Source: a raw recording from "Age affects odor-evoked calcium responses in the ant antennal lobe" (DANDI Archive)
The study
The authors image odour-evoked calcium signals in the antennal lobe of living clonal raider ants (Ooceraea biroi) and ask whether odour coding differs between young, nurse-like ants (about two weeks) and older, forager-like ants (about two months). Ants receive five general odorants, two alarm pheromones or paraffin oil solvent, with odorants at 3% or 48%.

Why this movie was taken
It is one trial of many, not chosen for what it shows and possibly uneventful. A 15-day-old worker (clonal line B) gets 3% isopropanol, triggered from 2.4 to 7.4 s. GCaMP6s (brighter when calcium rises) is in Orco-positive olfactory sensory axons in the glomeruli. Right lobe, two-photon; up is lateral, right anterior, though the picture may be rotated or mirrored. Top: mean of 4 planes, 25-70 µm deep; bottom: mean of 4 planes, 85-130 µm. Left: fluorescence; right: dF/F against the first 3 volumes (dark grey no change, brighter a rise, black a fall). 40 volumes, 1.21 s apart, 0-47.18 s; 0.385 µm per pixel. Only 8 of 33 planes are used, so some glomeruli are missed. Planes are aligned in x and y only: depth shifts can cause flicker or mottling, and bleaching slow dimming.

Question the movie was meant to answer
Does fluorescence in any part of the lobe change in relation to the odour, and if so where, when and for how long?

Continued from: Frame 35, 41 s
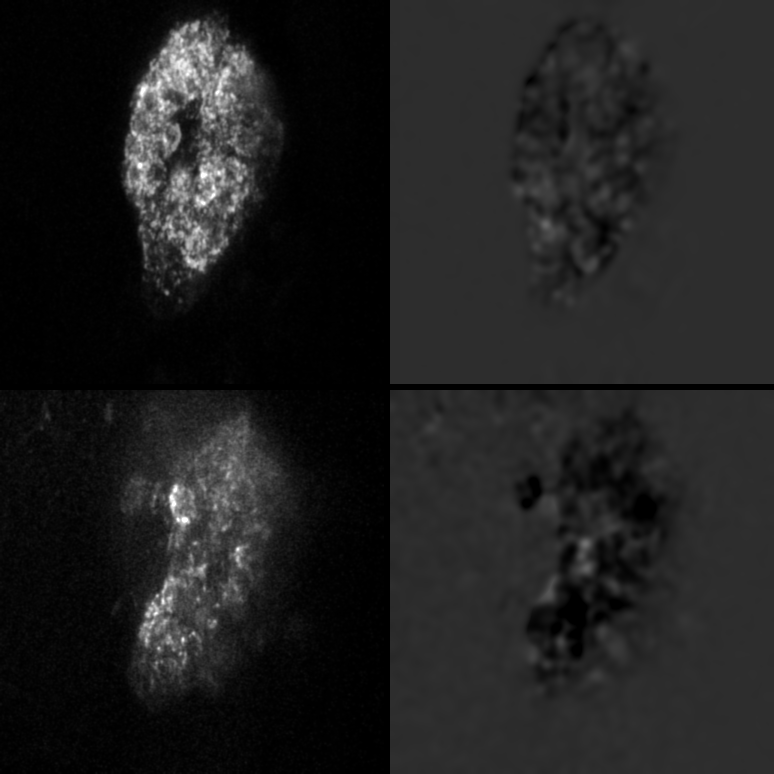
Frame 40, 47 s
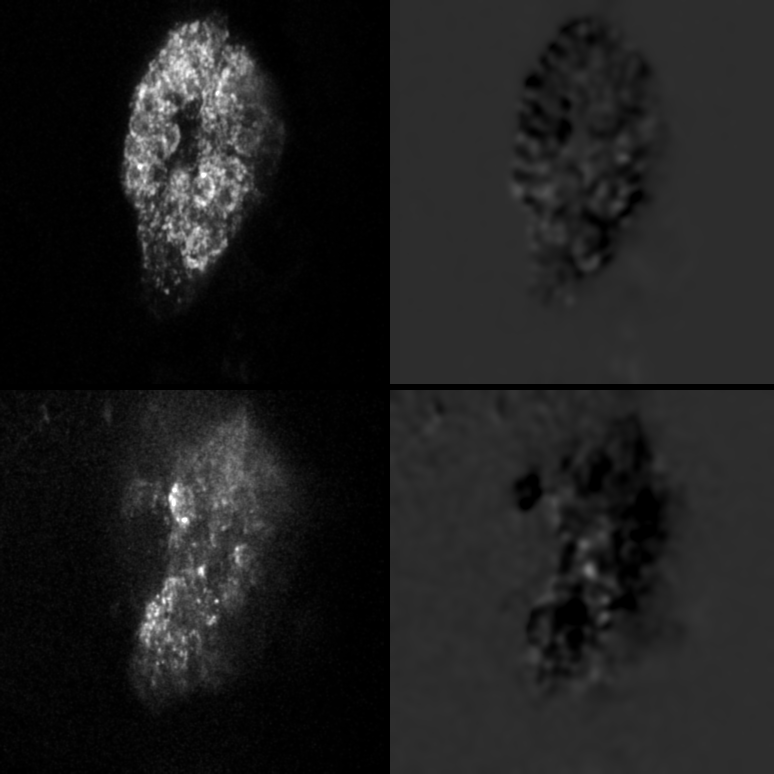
The trial ends with the lobe quiet almost 40 s after the valve closed, its one convincing response long over. The deep fall spreads through most of the medial cluster at 45 s, then eases slightly over the next two volumes, and along the anterior side it becomes more continuous. The deep lobe now averages about 13% below baseline and the shallow lobe about 8%; bleaching probably supplies much of this slow loss, and tilt its uneven pattern. One small central rise at 47 s is a punctum that had been bright before, probably a terminal carried back into the sampled planes. In the shallow lobe, alternating falls and rises beside the core accompany clearer rims on the medial glomeruli, again a change in anatomy.

The shallow lateral glomerulus therefore remains the best evidence of odour input: it rose about 2.4 s after the valve opened, held through the odour and returned to baseline by 18 s. The low dose probably drives few receptor types strongly. Weaker input elsewhere could be hidden by movement, lie in unsampled planes, or use receptors outside the Orco-positive neurons.

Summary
Odour binding to receptor-Orco channels excites antennal sensory neurons, whose axons carry the signal into antennal lobe glomeruli. GCaMP6s reports calcium in those terminals, the lobe's input. Until 4 s the terminals showed only mottling from movement. At 5 s, about 2.4 s after the valve opened, one shallow lateral patch about the size of a glomerulus rose 24%; it reached about 30% at 6 s, held at 23-28% to 8 s, fell to 12-15% by 10-12 s and was back at baseline by 18 s. A small deep lateral focus rose more slowly, peaked near 60% at 11 s and faded to baseline by about 35 s. The lobe as a whole was also 3-12% brighter from about 6 to 13 s. Meanwhile shallow glomeruli alternated between granular patches and rimmed profiles, and edge signals came and went, so the brain was moving in depth and tilt throughout. Fluorescence then sank slowly, by 47 s to about 13% below baseline in the deep lobe and 8% in the shallow lobe; bleaching and depth offset are likelier causes than inhibition.

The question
Yes, probably in one place. The shallow lateral glomerulus brightens from about 5 s, holds through valve closure at 7.4 s and decays over roughly the next 10 s. Movement does not explain it well: compared with other volumes showing the same anatomy, it is about 20% brighter during the odour, whereas late volumes vary by only 5%. The corresponding patch rises at the same time, more weakly, in another trial of this ant with the same dose, and does not rise in this ant's alarm-pheromone trial. Of two other ants given 3% isopropanol, one shows a similarly timed lateral rise and the other is unclear. The deep lateral focus is uncertain: it starts during the odour but keeps climbing afterwards, appears along with a new anatomical profile and is not reproduced in the other trial. The lobe-wide rise is not reproduced either. The late falls (29-47 s) are not odour-locked. Without a solvent trial, a response to the solvent cannot be ruled out, and weak input could be masked by movement or lie in unsampled planes.

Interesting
1. Several shallow glomeruli show bright rims around dimmer centres (2, 7 and 12 s). Orco-positive axons may end mainly in an outer shell, as in honeybees [PMC4148592]. I am moderately confident, since rims depend on the depth of the section. High-resolution stacks of fixed lobes, with synaptic and projection-neuron labels, would test this.

2. One compact deep glomerulus has an unusually bright edge throughout. It could hold denser axons, more GCaMP6s or higher resting calcium. The brightness is clear; its cause is unknown. A calcium-insensitive marker in the same axons would separate these, and finding the same glomerulus in other ants would show whether it is a fixed feature.

3. The responding glomerulus takes about 10 s to recover after a 5 s odour. Lingering vapour, slow receptor recovery or slow calcium clearance could each cause this, and movement blurs the exact course. I am confident of the response and less so of its tail. Measuring vapour at the antenna, varying the pulse length and adding a calcium-insensitive marker would separate them.

